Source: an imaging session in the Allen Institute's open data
# A visual cortex neuron that fires when most of its imaged inputs let go

When a drifting grating appeared in front of this mouse, two thirds of the excitatory inputs imaged on one cortical neuron released more glutamate. The neuron barely answered. When the grating vanished, those inputs dropped back, and a quarter of a second later the neuron often fired, sometimes in a burst. Anyone predicting its response to gratings from its average excitation would have got the sign wrong.

A small minority of its inputs did carry the signal that it reported. Twelve of 140 sites became more active as the grating ended. Two of them, on separate branches, rose about 100 ms ahead of the cell, and responded to the offset five times more strongly when the mouse ran. They led its firing during films as well. All of this comes from one neuron in one session, so it shows what a cortical cell can do and says nothing about how common such cells are.

## The cell and the experiment

Pyramidal neurons in layer 2/3 of primary visual cortex collect thousands of excitatory synapses, from other cortical cells and from the thalamus. Local interneurons inhibit them. They fire rarely, and a central question is how the few messages they send relate to the many they receive.

Here both sides were watched at once. The cell body lay 132 µm deep in a 16-week-old male mouse. Its depth and spiny dendrites suggest a layer 2/3 pyramidal cell. It carried a red calcium indicator, RCaMP3, which reports firing, and a green surface sensor, iGluSnFR4f, which is known to detect glutamate release at single synapses (Nature Methods 2025, PMC12904790). A SLAP2 two-photon microscope scanned the cell body and eight stretches of dendrite, in two planes 19 µm apart, more than 100 times a second for 63 minutes.

The dendrites held 140 glutamate sites, each probably one synapse or a few close neighbours. The cell body produced 567 calcium events, about one every six seconds. The 114 that more than doubled its fluorescence are called bursts here, although spikes were not recorded directly.

The mouse had no task and was free to run on a disc. It saw 149 full-screen, full-contrast gratings, drifting in eight directions for two seconds each and separated by one second of grey, plus 18 blank trials. It also saw up to five repeats each of natural film clips, scrambled versions of those clips, and a moving stripe pattern called zebra noise.

## 1. The cell signals that a pattern has gone

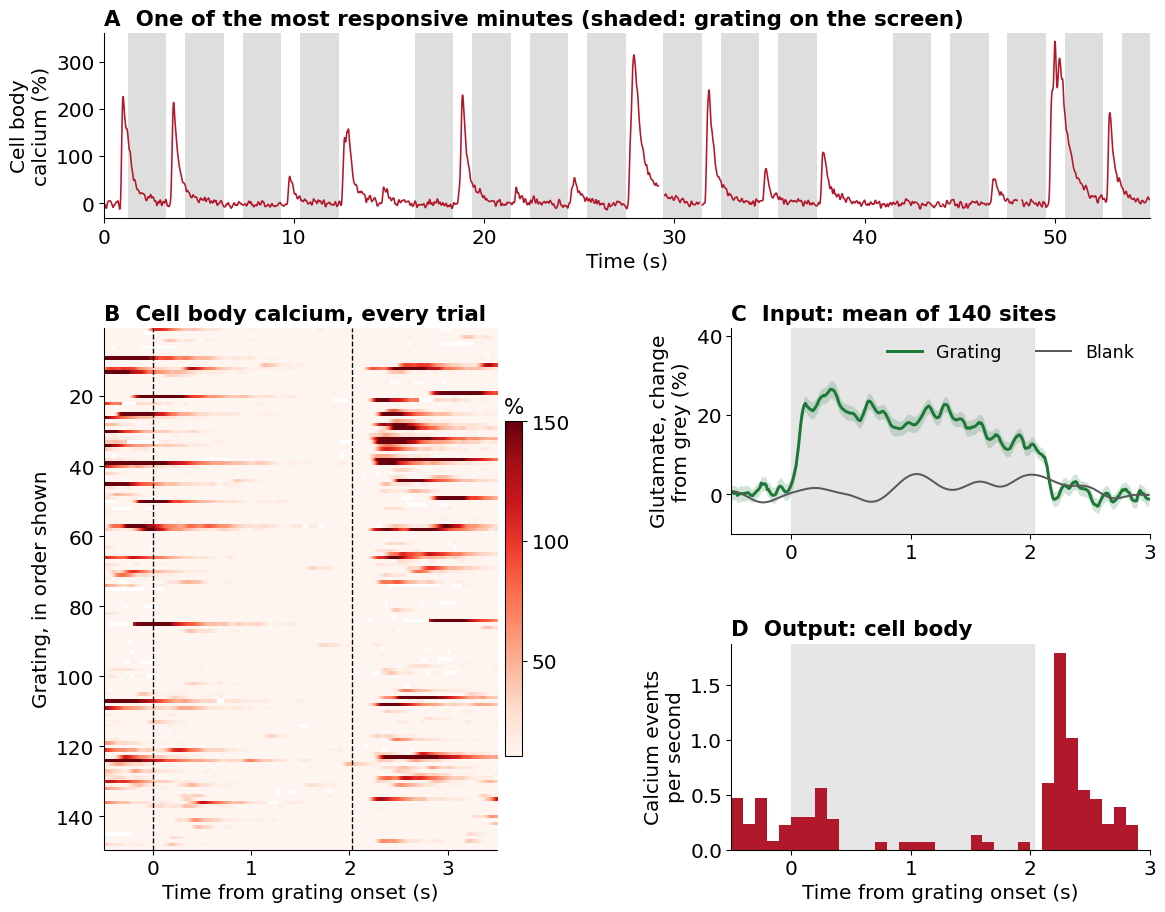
During gratings the cell produced 0.10 events per second, much like the 0.08 on blank trials. Twenty of those 28 events came in the first 0.4 s, as either a weak onset response or the tail of its response to the previous grating. For the rest of the grating it was almost silent, at 0.03 per second.

Between 0.1 and 0.5 s after the grating ended, the rate jumped to 1.0 per second, higher than in any of 2,000 random shifts of the record. The cell fired after 57 of the 149 gratings, with a median delay of 246 ms. It gave 25 bursts in the second after offset and only two during the gratings themselves, which lasted twice as long.

What mattered was the disappearance. Offsets of all eight directions could trigger the cell, with no clear preference among them. So could the end of a film, which was followed within a second by an event on 9 of 15 occasions when the screen went grey, and on 6 of 19 when it cut to another film. Prolonged grey did not keep the cell firing. The mouse did slow after gratings, from an average of 20 to 14 cm/s, but only from about half a second on, too late to explain the response.

The response also waxed and waned. In some blocks the cell answered seven of eight gratings, and in others none. Neither running nor elapsed time explained this. It did follow the resting green brightness of the cell body (correlation 0.62 across 19 blocks), which could reflect brain state, blood flow or focus.

## 2. Its average excitation does the opposite

Gratings raised glutamate significantly at 94 of the 140 sites, compared with the preceding grey. These grating-driven inputs reached half their response in 73 ms, a delay that held within a few milliseconds across the three thirds of the session. The mean signal over all sites rose by 19%, against 1% on blank trials. Such percentages describe the signal above the sensor's resting glow, and total brightness rose by about 6%. Fifty-seven sites were tuned to the grating's direction or orientation, but their preferences were scattered. Together they delivered nearly the same increase, 15 to 21%, for every direction.

In the half second when the cell fired most, mean glutamate was back at its grey level, 16% below its level during the grating. It fell on 133 of the 149 trials. Even in the tenth of a second just before an offset event, it was 10% lower than during the grating that the cell had just ignored.

The reversal appeared in both planes and in both running and still periods. It also held for the 105 sites on the four stretches where bursts produced a clear dendritic calcium signal, which ties those stretches to this cell. The other 35 sites may not all belong to it.

One likely explanation is inhibition, which was not measured. In other work, large stimuli suppress most neurons in mouse visual cortex (Current Biology 2013, PMC3661981). High-contrast gratings recruit somatostatin interneurons, while layer 2/3 pyramidal cells as a group respond better at low contrast (eLife 2020, PMC7591255). Alternatively, the grating-driven synapses may simply be weak. This recording adds that the cell's silence came with no net withdrawal of excitation on the imaged branches. The extra glutamate faded by nearly half over the two seconds, but it arrived throughout the grating and failed to make the cell fire.

## 3. Twelve sites announce the offset, some early and some late

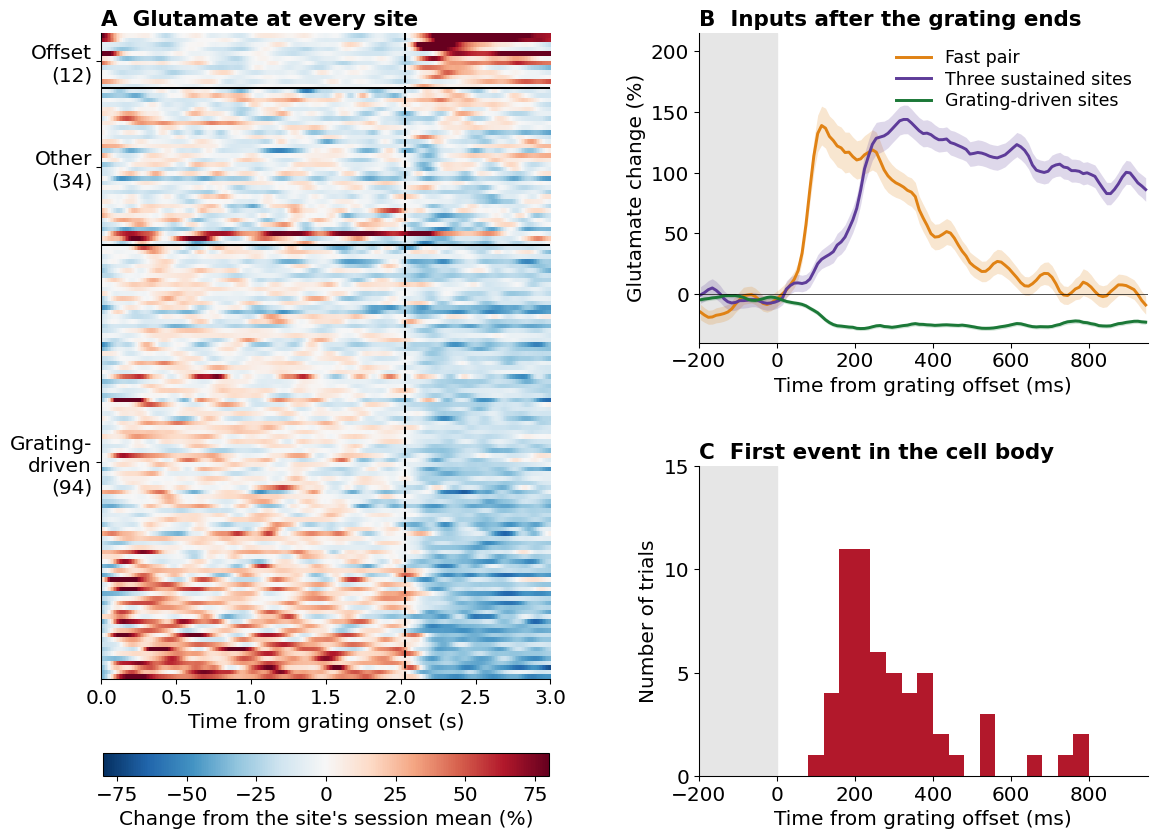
Twelve sites, 9% of the total, released more glutamate after the grating ended. Eleven of them emerged independently in odd and in even trials. Their combined gain made up only about a quarter of what the other sites lost.

The five strongest fell into two kinds. Two, called the fast pair from here on, reached half their response 77 and 80 ms after offset. They peaked at about 2.4 times their previous level and subsided within about 0.7 s. Three others, one of them on a stretch not tied to this cell, rose later, at 189 to 272 ms, and stayed up. On blank trials these sustained sites remained 37 to 88% above their level during gratings, whereas the fast pair did not differ significantly. The fast pair reported a change, and the sustained sites reported that the screen was empty.

The order of events was therefore as follows. The fast pair rose at about 80 ms. The grating-driven inputs were halfway down at 105 ms. The cell body's average firing was halfway up at about 180 ms, around the time the first sustained sites joined in.

The fast pair was no echo of the cell's own firing. It came first, and it still rose by 65% on trials when the cell body gave no event, compared with 115% when it did. Across trials, a larger response at the pair went with more firing (correlation 0.35).

The sustained sites resemble suppressed-by-contrast neurons, which are known in the retina, thalamus and visual cortex (Frontiers in Cellular Neuroscience 2018, PMC6119723). Where these particular axons came from is unknown. A reasonable guess for the cell's 100 ms lag is that offset excitation arrives while the grating's inhibition is still fading.

Rebound from inhibition is a rival explanation. In anaesthetised mice, visual cortex neurons can rebound after interneurons are driven artificially, most strongly when visual drive is high (Journal of Physiology 2025, PMC12369306). Here the amount of glutamate during a grating did not predict the firing after it (correlation 0.08). That gives rebound no support, but without a measure of inhibition it cannot be excluded.

## 4. The fast pair also leads the cell during films

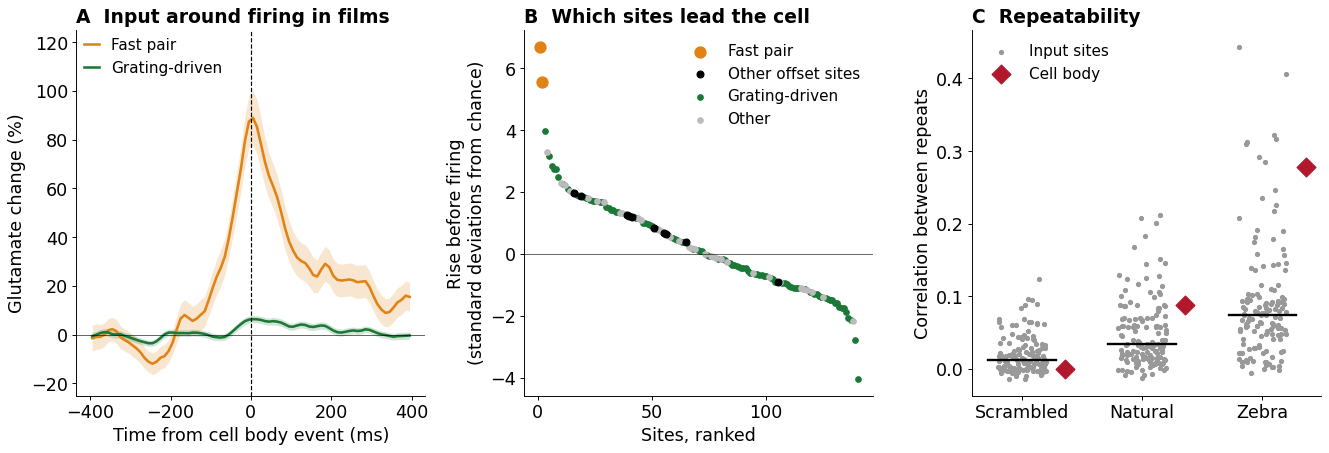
If the fast pair matched the cell only through an accident of grating timing, the link should vanish with other stimuli. It persisted. Across 385 well-separated events during films and zebra noise, glutamate at the pair was 30% above its usual level from 120 to 20 ms before the event. The two sites ranked first and second of all 140 for the reliability of this early rise.

The 94 grating-driven sites rose by only 0.3% in the same window. They did rise at the last moment, by about 6% as the event began, when the pair was up by about 85%. The many small increases added up. Mean glutamate over all sites was 10% above usual at that moment, and the pair supplied only about an eighth of the excess. During films, then, the cell fired when its average excitation rose, with the pair rising earliest and most.

Several other results keep this from being a story of two synapses commanding a cell. Only 18% of the pair's 300 largest glutamate transients were accompanied by an event, against about 5% by chance. The pair was nearly as active at the same film moment on other repeats, 25% above usual, so much of the link reflects a shared taste in images. The other ten offset sites led the cell only weakly. Even a weighted combination of all 140 sites distinguished imminent firing from silence just 62% of the time on held-out data, where guessing gives 50%. It did about as well with the offset sites removed.

The pair is best read as a visible sample of a larger group of inputs that share the cell's preference. That fits the known tendency of similarly responding visual cortex neurons to connect (bioRxiv 2023, PMC10054929).

## 5. The pair shares one message across two branches

The two fast sites lay on different branches in different planes, too far apart in depth to be one synapse seen twice. One was about 110 µm from the cell body. Yet their film responses were as alike as the noise allowed. Averaged over separate sets of repeats, each matched the other (correlation 0.29) about as well as it matched itself (0.28 and 0.32). None of the other 9,729 pairings exceeded 0.17.

They also fluctuated together within about 50 ms of each other. During zebra noise, their simultaneous release was correlated about twice as strongly as the stimulus alone could explain. One guess is that a single axon contacts the cell twice. Two tightly coupled presynaptic neurons would look similar.

The twelve offset sites were spread over four stretches of dendrite, but most had company. Nine lay within 3 µm of another offset site, against about two by chance (p = 0.001), forming four tight groups. Two of the groups each joined a transient site to a sustained one, with almost independent activity, so these are probably separate synapses. The other two surrounded the members of the fast pair, whose three neighbours shared part of their signal and may be picking up stray light or glutamate. Without those three the excess was no longer significant (p = 0.11). Offset synapses may therefore gather in twos and threes, or the twelve sites may represent as few as nine inputs.

There was no sign of larger clusters of offset sites on the scale of 10 µm. Orientation was only weakly organised: tuned sites 2 to 10 µm apart differed in preference by 39°, against 42° by chance.

## 6. Running turns offset responses into bursts without making them more frequent

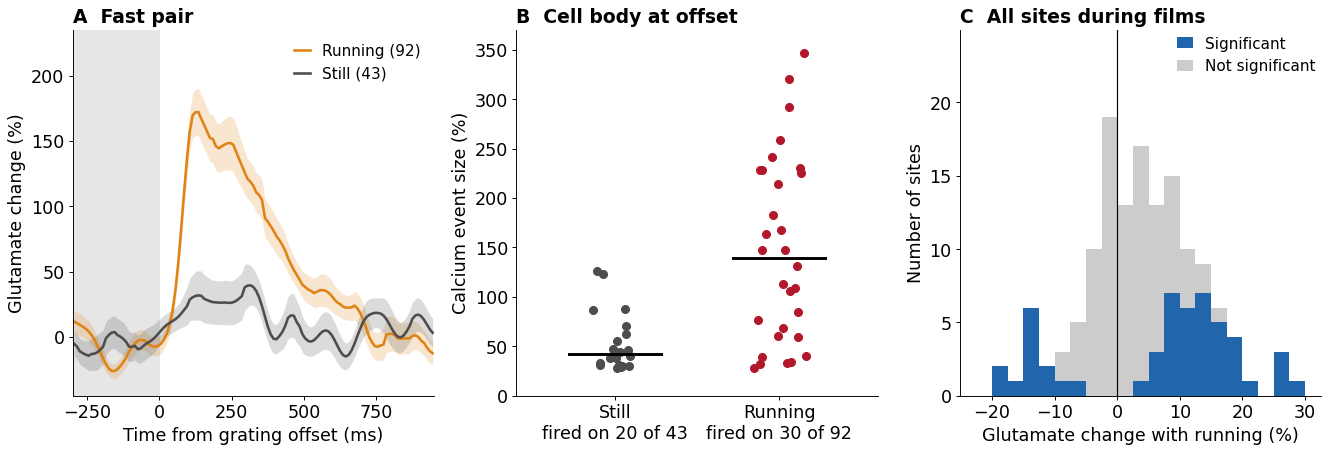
The mouse ran for 55% of the session, at a median of 30 cm/s. Running changed the offset inputs greatly. Averaged over the response, the fast pair rose by 112% after gratings when the mouse ran and by 23% when it was still, from almost the same starting level. The three sustained sites rose by 141% versus 56%. The grating-driven majority gained less, responding to gratings by 47% versus 31% above the preceding grey.

When the cell fired at offset, its median event was a 139% rise in fluorescence during running and 42% during stillness. Nineteen of 30 running responses were bursts, compared with 2 of 20 still responses. The mouse ran far more early in the session, but the effects on both input and output survived allowance for elapsed time. The pair's response was larger with running in 9 of the 11 blocks that contained both states.

The surprise is that the cell was no more likely to respond. It fired after 33% of gratings during running and 47% during stillness, a difference within chance (p = 0.13). A still mouse's neuron could evidently detect the offset with little help from the fast pair.

During films, running did much less. Within a showing, mean glutamate rose by 4%, with 38 sites increasing and 13 decreasing, and changes this small could include brain movement. The fast pair's average level did not rise. The cell's events were about the same size in both states. They were rarer during running, 0.12 versus 0.20 per second, but that difference was not significant within individual showings.

Running is known to alter response size in both visual thalamus and cortex (Nature Communications 2018, PMC6242985). Here an amplified offset signal was already present in the glutamate reaching the cell. One guess is that running strengthens both offset excitation and inhibition, so that threshold is crossed no more often but each crossing goes further. Arousal could be the real cause, since no pupil or eye measurements were available.

## 7. Scrambling a film removes most bursts while barely reducing the input

Films also showed a gap between the amount of excitation and the amount of firing. Mean glutamate was only 5% lower during scrambled clips than during natural ones, yet the cell's calcium activity was about half as great (p = 0.004 across 29 showings). The loss lay mainly in bursts, which fell from 25 to 10 in about 14 minutes of each kind of clip. Events of any size were not significantly rarer, at 0.11 versus 0.14 per second. The mouse ran a similar share of the time in both.

Scrambling also weakened repeatable timing. Responses repeated above chance at 128 sites for zebra noise, 106 for natural clips and 63 for scrambled clips. The median site's correlation between single repeats, in tenths of a second, was 0.075, 0.034 and 0.012 respectively. The cell body exaggerated this ordering, with 0.28, 0.09 and zero. It was more reliable than its typical input when the stimulus suited it, and not reliable at all for scrambled clips. Some of its advantage may come from its brighter, cleaner signal.

A threshold for bursting may account for this, favouring moments when suitable inputs rise together and stay up. The fast pair's average activity cannot explain it, because the pair was at least as active during scrambled clips. The films themselves were not available, so the exact form of the scrambling and the image features that drove the cell are unknown.

## What this cell suggests

The measured result is that, with gratings, this neuron's output resembled a small minority of its imaged inputs and ran opposite to their average. The two fastest members of that minority lay on separate branches, rose ahead of the cell, and gave much larger offset responses during running. With films the same two inputs led, but firing coincided with a modest rise in the average as well.

The working explanation is that the broad, sustained excitation from a grating is cancelled by inhibition, leaving well-timed inputs to decide what the cell reports. It remains a hypothesis. Glutamate signals do not give a synapse's electrical strength, and the imaged sites were a small sample from near the depth of the cell body. Offset inputs might be far more numerous elsewhere on the tree. Recording the cell's voltage would separate these possibilities: inhibition should be strong throughout the grating and should fade during the 100 ms between the fast pair's rise and the cell's firing.

